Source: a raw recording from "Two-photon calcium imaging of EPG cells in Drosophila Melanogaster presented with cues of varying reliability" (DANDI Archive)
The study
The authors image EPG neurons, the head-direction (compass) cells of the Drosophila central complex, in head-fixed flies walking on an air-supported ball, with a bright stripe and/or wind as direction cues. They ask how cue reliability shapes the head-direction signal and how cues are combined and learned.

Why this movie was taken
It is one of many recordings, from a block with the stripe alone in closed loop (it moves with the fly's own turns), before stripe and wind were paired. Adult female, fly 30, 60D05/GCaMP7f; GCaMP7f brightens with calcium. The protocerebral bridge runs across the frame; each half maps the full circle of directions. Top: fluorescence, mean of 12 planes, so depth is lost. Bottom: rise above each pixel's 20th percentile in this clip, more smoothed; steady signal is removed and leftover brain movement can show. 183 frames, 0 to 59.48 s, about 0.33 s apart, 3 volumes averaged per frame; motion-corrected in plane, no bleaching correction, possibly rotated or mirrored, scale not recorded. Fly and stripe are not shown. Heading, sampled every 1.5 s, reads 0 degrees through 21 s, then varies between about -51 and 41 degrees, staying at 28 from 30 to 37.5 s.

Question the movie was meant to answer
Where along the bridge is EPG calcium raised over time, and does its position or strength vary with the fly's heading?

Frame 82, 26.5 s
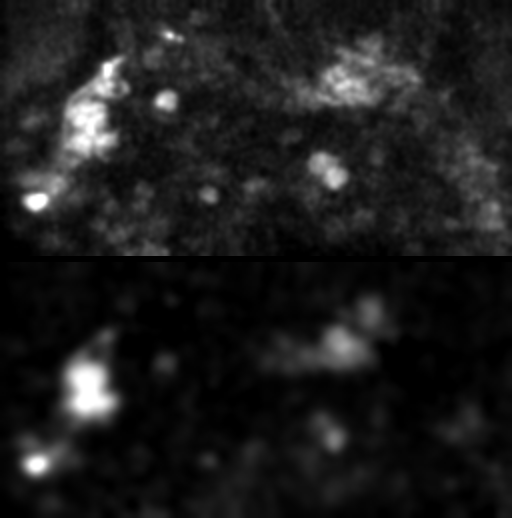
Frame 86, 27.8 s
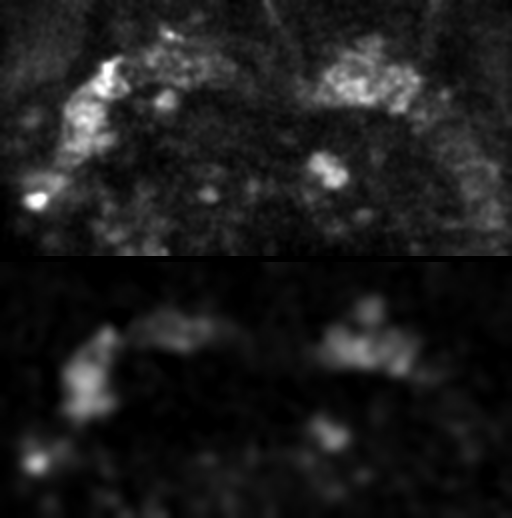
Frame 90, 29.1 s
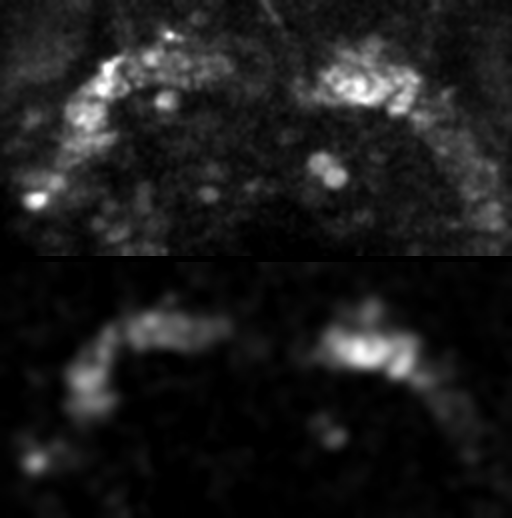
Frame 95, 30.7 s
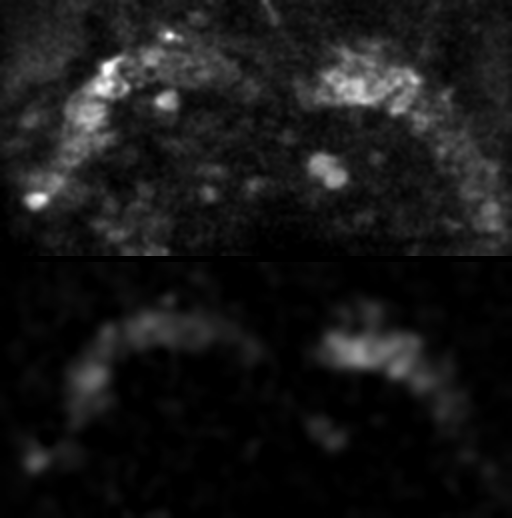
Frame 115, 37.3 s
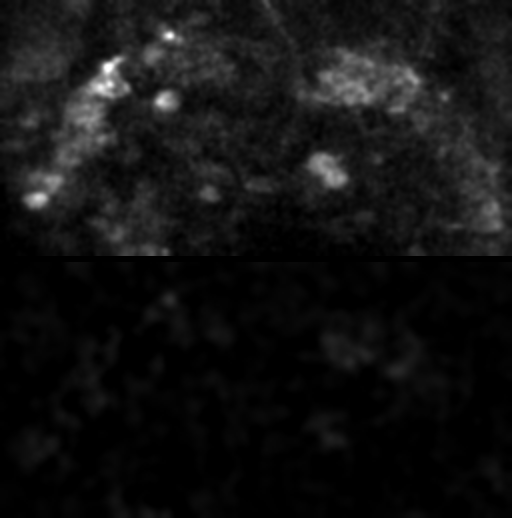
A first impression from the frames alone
Old and new directions stay active together for seconds, and the old one later wins without a visible sweep. Seen in frames: from 27.8 to about 32.0 s the brighter limb carries two elevated zones, the original middle site and the inner arch, joined by a narrower neck. The middle site partly recovers at 28.8 s, remains faintly raised at 32.0 s, and by 35.6 s is the main peak while the inner arch is near baseline. Heading reads 28 degrees throughout 30 to 37.5 s. Established: broad inhibition should favour a single bump. Inference: coexistence this long is poorly explained by sensor decay alone. The return could be competition between two candidate headings, settled by changing relative gain instead of rotation, possibly a slipped estimate against a stripe-anchored one.

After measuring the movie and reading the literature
Compass signal jumps, widens, fades and partly returns
In one event in one fly, the brain's compass signal moved to a new position within about a second, covered an unusually wide stretch for several seconds and then partly returned; whether that was one wide signal, two neighbouring ones or fast switching could not be settled.

EPG neurons hold heading as a calcium bump copied in both halves of the bridge. The first reader saw old and new directions lit together for seconds, the old later winning. The decisive test, unaveraged volumes with full-rate heading, cannot be run here: each frame averages three volumes and 12 planes, and that averaging could itself turn a fast-moving bump into a wide or double one. This is one event in one fly.

Seen: in three frames the inner arch rose from 7 to 69 and the right outer zone from -1 to 115, while the left middle fell from 183 to 64 and rebounded to 97. Two left zones stayed raised to about 32 s and the middle dominated by 35.6 s. On the right the profile was 21-27 samples wide, against 10-16 at other active times measured. Summed signal rose briefly, then fell about threefold.

The exact old pattern is not needed after 28.4 s: its fitted weight reaches zero at frame 88, and given an intermediate pattern all four versions of it get zero in three of three epochs to frame 104, then 0.06-0.10 against 0.42-0.47 at 106-111. So what won later lies mainly between old and new. This rests largely on the left half; the right alone cannot separate old from intermediate.

Whether there was one bump or two is open, and one test goes against my first reading. With a control that now works (38 of 42 synthetic pairs recovered, 1 of 14 wide bumps misread), the right half at frames 93-105 prefers two bumps in 18 of 36 model variants, against 4 of 108 in nine comparison epochs, though in 0 of 24 at frames 86-92. The left half is not specific. Left middle and arch anticorrelate after detrending (r = -0.57, n = 17), but right middle and outer zones do not (+0.33). I put one uneven broad bump at about 40%, two neighbouring bumps at 25%, alternation at 20%.

Cause is untested. Constant heading does not generally widen the bump in the other movies. The lower brain field switches level near 33.4 and 36.5 s, at the return and its loss; in quiet frames this moves bridge values by at most about 5 units and the shift began before the first switch, so movement is unlikely for the onset but not excluded for the return.

Of five other movies, two have sustained broad profiles, one of them always wide; coexistence was not scored. The nearest paper opened is the source itself, which fits one bump per time point, discards poor fits and reports width changing with cue intensity. What is left as new is one transient of modest interest.

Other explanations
1. Two neighbouring bumps, new plus intermediate, at frames 93-105, settled by relative strength: about 25%. For: two-bump preference on the right, detrended middle-arch r = -0.57. Against: not preferred at 86-92; right middle and outer zones do not anticorrelate (r = +0.33). The first reader's form, with the exact old pattern persisting, is disfavoured by checks. The right half alone does not separate old from intermediate (lower fitted peak 87-88 degrees; old epochs 75-94).

2. One narrow bump alternating or moving within the averaged frames: about 20%. For: 3 volumes per frame, left anticorrelation, dip and rebound at 28.4-28.8 s. Against: right zones positively correlated. Cannot be tested here.

3. Brain movement or depth shift: about 10%. For: lower field switches level at frames 89-90, 103-104 and 111-112; the later return (from 104-106) and loss (112) coincide with switches. Against: the shift starts at frame 86; in the quiet period the switch changes bridge zones by at most about 5 units, though with almost no bump; after 38 s the outer/inner ratio is higher, not lower, in the low state (0.62 against 0.53), opposite to what would explain 0.43.

4. Sensor decay: about 5%. Against: rebound at 28.8 s; inner middle zone falls with an apparent constant of 10.5 s while arch and right outer zone fall at about 3 s.

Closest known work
Nearest: PMC12321575 (opened, passages). Same dataset; bump width varies with cue intensity and across flies. Left as new: only one transient within a minute, shift then widening then partial return, mechanism open.

PMC13450861 (opened, passages): model in which large bump excursions broaden the time-averaged profile while the instantaneous bump stays narrow; matches rival 2. Theory.

PMC10060160 (opened, passages): mouse head-direction cells; network gain covaries with reset, falls in darkness when drift rises. Imposed cue changes, other species.

PMC5440168 (opened, passages): fly E-PG bump about 100 degrees wide; amplitude but not half-width varies with angular velocity.

PMC9729112 (opened, passages): bump amplitude correlates with rotational speed.

PMC9584540 (not opened): multiple-bump ring-attractor theory.

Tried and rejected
- First one-versus-two control: noise not scaled to the signal, so pairs were missed. Replaced by checks, which weaken my single-bump reading.
- Heading tracking: right centroid correlates with heading at most 0.67 (+1 s lag, 26 samples, few independent events); not used.
- Stopping as the cause of widening: not supported by flat-heading spells.
- Saturation: 138 top-panel pixels at frame 85, 70 at frame 91; mildly understates the old peak, not the later zones.
- Automatic jump search in other movies: too noisy to count coexistence.
- One literature search could not run (quota), so the search is incomplete.

